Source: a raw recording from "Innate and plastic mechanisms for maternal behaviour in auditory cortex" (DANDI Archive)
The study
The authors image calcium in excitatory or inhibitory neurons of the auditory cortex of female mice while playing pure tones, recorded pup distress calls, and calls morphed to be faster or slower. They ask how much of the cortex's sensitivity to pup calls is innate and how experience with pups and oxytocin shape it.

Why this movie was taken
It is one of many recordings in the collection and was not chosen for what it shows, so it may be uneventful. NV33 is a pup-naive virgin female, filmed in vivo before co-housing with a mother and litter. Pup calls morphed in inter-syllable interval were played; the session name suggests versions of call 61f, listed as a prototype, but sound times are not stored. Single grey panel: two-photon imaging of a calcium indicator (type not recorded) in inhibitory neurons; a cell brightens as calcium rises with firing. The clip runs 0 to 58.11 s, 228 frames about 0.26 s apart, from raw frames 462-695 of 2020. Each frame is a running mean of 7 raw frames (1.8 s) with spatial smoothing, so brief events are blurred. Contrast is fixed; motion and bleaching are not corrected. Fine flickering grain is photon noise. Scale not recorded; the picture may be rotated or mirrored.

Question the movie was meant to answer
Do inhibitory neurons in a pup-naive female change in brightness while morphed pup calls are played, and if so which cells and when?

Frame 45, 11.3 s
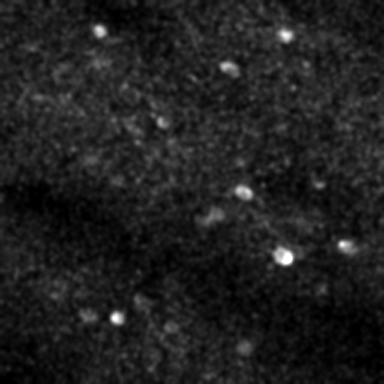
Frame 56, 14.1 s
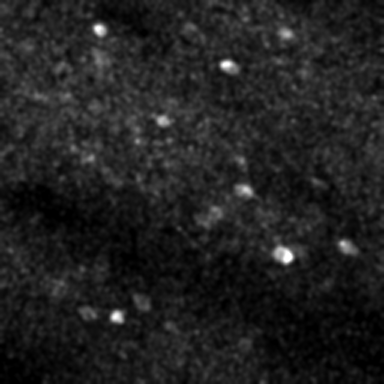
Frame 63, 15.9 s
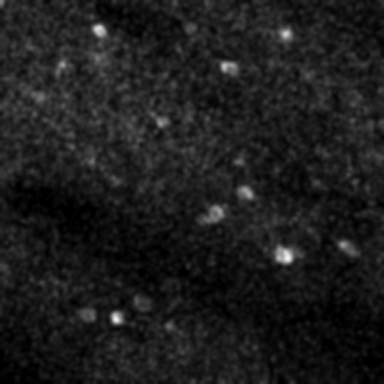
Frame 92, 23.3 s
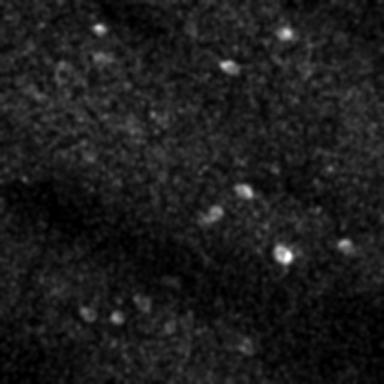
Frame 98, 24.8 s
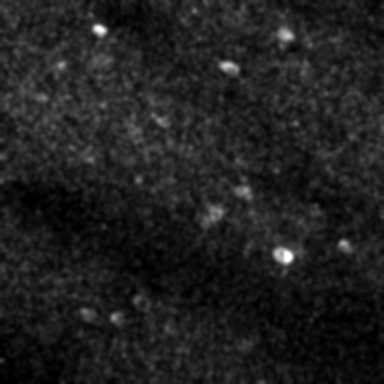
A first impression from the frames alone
Two faint structures on opposite sides of the dark band come into view mainly between haze crests, suggesting the tissue moves in depth on the same ten-second cycle. Seen: the faint lower soma is visible near 8-11, 19.7-23, 28-34, 38-40, 43, 51.5 and 58 s. It is weak or absent near 4.9, 13-16, 24.8-26.9, 36, 44.5-47 and 54.8 s. The ring in the upper haze shows near 8-10, 21.5-23.3, 28-30, 38 and 51.5-53 s, and the same site shows a spot or partial arc near 4.9, 14.8-16, 24.8-26.4, 36, 45.8 and 56.3 s. Inference: a stereotyped movement, perhaps a startle-like or arousal-related movement at each sound, may displace the brain in depth. This weakens the summary statement that soma shapes did not repeat with each rise, and it bears on whether the haze rhythm is calcium at all. The match is loose, since the lower soma lingers at 34.3 s and appears at 43 s.

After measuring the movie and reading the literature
Ten-second brightness clock; depth movement not shown
A tiny spot in a pup-naive mouse's auditory cortex brightens every ten seconds, probably with the sounds, while a nearby outline and a distant cell become fainter; movement of the brain in depth was not needed to explain most of this, but could not be measured directly or fully ruled out.

Depth, the quantity the reader's inference needs, could not be measured: there is no depth stack, anatomical channel or video, and my substitute failed its control. What follows is indirect.

The observation is partly right. The lower soma brightens and fades strongly and was dimmer after the haze crest in 5 of 5 testable cycles. Its rhythm does not survive correction for 15 traces (p 0.11). The ring does not vanish. The arc's raw brightness is nearly constant while nearby tissue brightens, but a ring template that masks the spot is weaker at crests in 6 of 6 cycles, 0.77 against 0.96, with fold p 0.10. The firmest event is the spot on its edge, which peaks in 6 of 6 cycles on a 40-frame (10.24 s) clock (corrected p 0.003).

Activity explains most of this more simply than focus. In 3 of 3 recordings of this mouse the haze peaks at nearly the same phase counted from raw frame zero, with crest maps correlating at 0.76 to 0.85. No significant whole-field rhythm appears in 0 of 3 other animals' movies beyond chance (p 0.09-0.41). Three of three clearer outlined somas do not fade at crests. Lower-tissue texture does not follow the haze, while the same method recovers lateral drift. The lower soma's rhythm is absent in 2 of 2 same-field movies that keep the haze clock. A schedule tied to acquisition suggests sound; this is inferred, as sound times are missing.

Several measurements go against me. Besides the ring, two faint outlines weaken at crests, though not significantly. Upper texture follows the haze, and lower texture weakly follows the lower soma. The soma's constant width excludes defocus in thin optical sections but not clearly in thick ones, and its pattern match does not discriminate. The spot is small and so the least protected from depth shifts. A depth contribution therefore remains possible, about 30%; as main cause about 15%.

Averaging seven frames cannot create a 40-frame cycle, but it blurs onsets and could hide brief depth jumps. The clip holds fewer than six full cycles from 234 of 2020 frames.

The nearest paper opened, PMC7318612, describes depth artefacts and measures them with a reference volume. PMC13326863 shows sound-evoked twitches. PMC9525174 describes offset and suppressed auditory responses, rare suppression in tagged interneurons. The source could not be opened. What is left as new is one locked spot in one clip, and an unproven suppressed soma. Cause and mechanism are untested.

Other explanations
1. Depth movement on the cycle as main cause of both changes: about 15%; a smaller contribution, especially to ring, faint outlines and spot, about 30%. FOR: ring fainter in 6 of 6 cycles, 2 of 2 other faint outlines lower though not significantly; sound-evoked twitches exist; micron shifts affect small structures most. AGAINST: 3 of 3 clearer outlined somas do not fade; no significant lateral lock; lower texture does not follow haze; lower soma does not repeat in 2 of 2 same-field movies that keep the haze clock.
2. Spontaneous activity of the lower soma that fell in step by chance: about 40% for that soma. FOR: Holm p 0.11; 0 of 2 repeats. AGAINST: 5 of 5 cycles.
3. Calcium driven by arousal or movement at each sound, not sound itself: about 20%. Untestable without video; still activity.
4. Processing: the centred 7-frame mean and smoothing cannot make a 40-frame period, and cycle shifts keep that smoothing. They do blur onset by 1.8 s and could hide brief depth jumps. Contrast is fixed. About 3% as cause.

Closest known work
Nearest opened for the claim tested: PMC7318612 (passages read). It shows that z shifts of several microns change two-photon brightness, badly for small boutons and relatively little for somas about 10 um wide, and measures depth against a reference volume. Same concern; here no reference volume exists.
PMC13326863 (passages read): tones evoke whisker and body twitches, with excitatory auditory-cortex cells excited or suppressed. Same possible confound; differs in cell class and has video.
PMC9525174 (passages read): response clusters including offset and suppressed contained every cell type, although sound suppression was almost never seen in tagged or putative interneurons in another analysis. Similar to a dimming soma; differs in method and stimulus.
PMC13321355 (passages read): cites the source on excitation and inhibition; no matching test in the passages read.
PMC9905016 (opening only): lead for movement-driven sound responses.
PMC7677212 (source): not openable.
Left as new: only this instance, one spot in one clip of one mouse.

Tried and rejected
Session-difference depth axis: failed control; for the record it had a weak fold (p 0.043). First texture prediction of the lower soma (r 0.48) fell to 0.16 once bright cells were masked before filtering. Earlier claim that the ring loses contrast only from its surroundings: withdrawn, template gain falls in 6 of 6 cycles. Earlier use of unchanged soma shape as strong evidence: withdrawn, thick-section defocus would look similar. Ring minus centre: no clock (p 0.59). Whole ring outline raw brightness rose 157 to 177 (p 0.001), unlike the arc. Cell B passes correction here (Holm p 0.004) but 0 of 2 elsewhere. H is lower after crest in 4 of 5, 4 of 5 and 6 of 6 cycles, but its folds are not significant.

